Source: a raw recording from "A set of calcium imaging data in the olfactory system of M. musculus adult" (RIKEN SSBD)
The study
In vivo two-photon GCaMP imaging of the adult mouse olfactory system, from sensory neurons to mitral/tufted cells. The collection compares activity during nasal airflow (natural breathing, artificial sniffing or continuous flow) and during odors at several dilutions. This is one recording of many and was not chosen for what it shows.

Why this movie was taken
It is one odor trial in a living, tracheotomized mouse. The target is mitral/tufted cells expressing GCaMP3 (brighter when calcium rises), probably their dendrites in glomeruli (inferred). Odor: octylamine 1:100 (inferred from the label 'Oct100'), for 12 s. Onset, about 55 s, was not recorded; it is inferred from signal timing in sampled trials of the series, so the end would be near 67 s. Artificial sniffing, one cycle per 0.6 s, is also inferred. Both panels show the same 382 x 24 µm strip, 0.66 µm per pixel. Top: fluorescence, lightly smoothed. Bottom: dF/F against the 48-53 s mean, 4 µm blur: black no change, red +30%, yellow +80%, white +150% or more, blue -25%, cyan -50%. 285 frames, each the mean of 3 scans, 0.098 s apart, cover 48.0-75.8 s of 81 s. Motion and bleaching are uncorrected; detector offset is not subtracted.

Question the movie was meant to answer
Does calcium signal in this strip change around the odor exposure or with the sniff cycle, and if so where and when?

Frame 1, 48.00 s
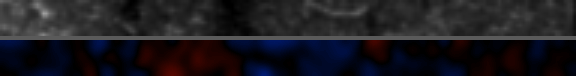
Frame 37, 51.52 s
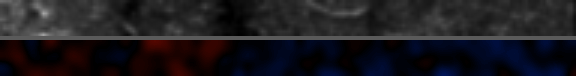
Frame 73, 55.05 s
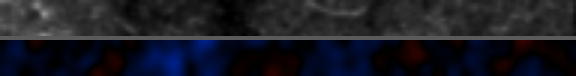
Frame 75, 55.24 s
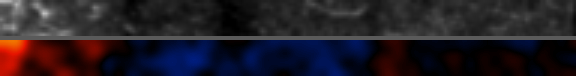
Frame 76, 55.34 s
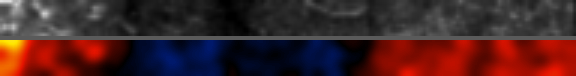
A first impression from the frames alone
A territory that ignores sniffing has its own slow rhythm, subdued under odor and much stronger afterwards. Seen: this tissue has almost no 0.6 s pulse at any stage. It drifts by about 10% before odor, stays near 10-40% during odor, then reaches 62-90% afterwards in swings lasting 1-2 s. A hot patch in the same part of the territory stands out at 51.13 s and again at 68.56 s, and a broader area including it is bright at 74.14 s, so the same dendrites may be active before and after. Known: juxtaglomerular and tufted cells can burst without sensory input, and mouse bulb shows offset responses. Inference: an intrinsically bursting glomerulus may be held down by neighbours during octylamine and released, with overshoot, at offset. It rises last after offset (about 68.2-68.6 s), which fits a secondary network effect better than direct sensory drive.

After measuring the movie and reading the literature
Sniff-insensitive patch brightens further after odor ends
In one mouse's olfactory bulb, a patch of nerve-cell branches that barely follows the sniff rhythm brightened a little during a smell and further around its end in all three repeats (clearly beyond its usual fluctuations in two), but it showed no regular rhythm and was not silenced by the smell.

What could not be tested comes first. There is no clean-air trial, stimulus trace, input imaging or inhibitor block, so the cause of any offset change is inference. All counts are one territory in one mouse, three trials.

The strip crosses four territories. Three (A, C, D) pulse with the artificial sniff throughout. The one between the two left gaps (B) hardly does: its 1.66 Hz component in the main movie is at most 1.9 times the off-frequency level, against 6.6-18 times for the others. Weak locking does appear in two other epochs of the repeats, so 'almost none' is right and 'none' is not.

B drifts irregularly before odor, largely independently of its neighbours' borders, with image shifts near a tenth of a pixel. It is probably real calcium signal but not a rhythm: each epoch holds two to four peaks and the spectral peak wanders between 0.28 and 0.74 Hz.

During octylamine B rises weakly, to 0.15-0.47 dF/F; haze could supply up to about half. B's mean stays above baseline, and absolute swings are not smaller than before odor in any trial. Relative to mean brightness they are smaller in two of three, the only support for 'subdued'.

Across odor offset, B goes up in 3 of 3 trials in fixed windows while the dark gap stays flat, and A and D fall in all three. C dips and recovers to about the same level. Measured against B's own fluctuations, the step is distinct in 2 of 3. In repeat _2 it lies within ordinary dF/F drifts, starts at 67.1 s before the neighbours have half-fallen, and becomes the record's largest step only after gap subtraction, narrowly with short windows. Step times spread over 1.3 s. B is not last to rise, since D re-rises later in every trial. Larger swings afterwards than during odor are clear in one of three. The repeated hot patch is B's general footprint.

The best account is an OFF response in a territory with little sniff drive, on top of a post-odor elevation that also affects A, C and D. Slow recruitment plus chance fluctuation, residual odor or a flow change remain open. Release from inhibition is untested, and glutamate imaging elsewhere found little evidence for lateral suppression of M/T cells (PMC8059884).

OFF responses are known in mitral cells (PMC4219419) and juxtaglomerular cells (PMC3578271), and background bulb activity persists without nerve input in rat (PMC3166066). The probable source paper could not be read. I rate this a new case of a known kind.

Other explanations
1. General post-odor state change (residual octylamine, valve/pressure change, arousal). For: A, C and D stay above pre-odor and their sniff modulation is 1.3 to 5 times pre-odor. Against as sole cause: B rises while A and D fall. About 0.27; may contribute.
2. Slow recruitment in odor plus ordinary fluctuations, with no true offset event. For: steady climb through odor, variable step time, and _2's step inside its own fluctuations. Against: main and _1 steps exceed every within-odor and post step. About 0.17.
3. First reader's intrinsic burster held down by neighbours and released with overshoot. For: A and D fall as B rises; relative swing size lower in odor in 2 of 3. Against: mean above baseline, absolute swings not reduced, no fixed period, not last to rise. About 0.07 in the strong form.
4. Motion, focus, haze or display. For: B correlates with the right gap (0.47-0.93); gap light could be up to about half of the odor-period rise; B versus x shift reaches -0.51 in _2 pre-odor; axial motion cannot be measured. Against: gap flat across offset, and the step survives gap subtraction. About 0.04.

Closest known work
Nearest opened: PMC4219419 (passages): mouse two-photon; mitral cells occasionally show off-responses, and long stimuli give slow and delayed responses. Same: OFF signal in output cells. Different: cells, not a sniff-uncoupled territory. Left as possibly new: only the combination of weak sniff lock with a post-offset elevation exceeding the odor-period level, in one territory.
PMC3578271 (passages): juxtaglomerular OFF responses whose latency tracks stimulus duration; authors attribute them to the glomerular network; no spontaneous transients in glomerular neuropil. Different: interneuron-layer cell bodies, dye loading, transient response.
PMC7378796 (passages): sniff-locking of sensory and M/T cells; sensory-neuron locking variable. Different: OFF responses not found in passages read.
PMC3166066 (passages): rat bulb spontaneous activity survives nerve block. Different: single units, rat.
PMC8059884 (passages): glutamate onto M/T cells includes prolonged increases returning slowly after offset; little evidence for lateral inhibition behind suppression, against the first reader's mechanism.
PMC3610170 (passages): awake sniff bursts can mimic offset responses; here sniffing is artificial (inferred), so less likely.

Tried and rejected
Spectra: no stable peak. Swing size in dF/F, F and relative F: no absolute reduction in odor; relative reduction in 2 of 3. After gap subtraction, swing SD in matched windows is 0.0055 before vs 0.0052 and 0.0060 in odor (main), 0.0073 vs 0.0098 and 0.0063 (_1), 0.0026 vs 0.0061 and 0.0115 (_2): two odor windows of six slightly lower. Cross-trial correlation of slow residuals -0.40 to 0.27: no consistent time-locking. Recurring hot patch: general footprint. Offset step as unique in uncorrected dF/F: failed in _2 (31 larger windows at 1.2 s, 13 at 2.4 s), and odor-onset steps are larger in _1. Sniff-phase shift between epochs: uninterpretable without the pump trace.
Processing: 3-scan averaging cannot create 1-2 s events but limits detail; 4 um blur mixes border pixels, so the core was used; the 48-53 s baseline is dim in B, inflating dF/F, so F was also checked; unsubtracted offset and display black level make absolute percentages unreliable; the excerpt ends at 75.8 s, so recovery is not seen, though pre-odor F is similar across trials (0.076-0.084).

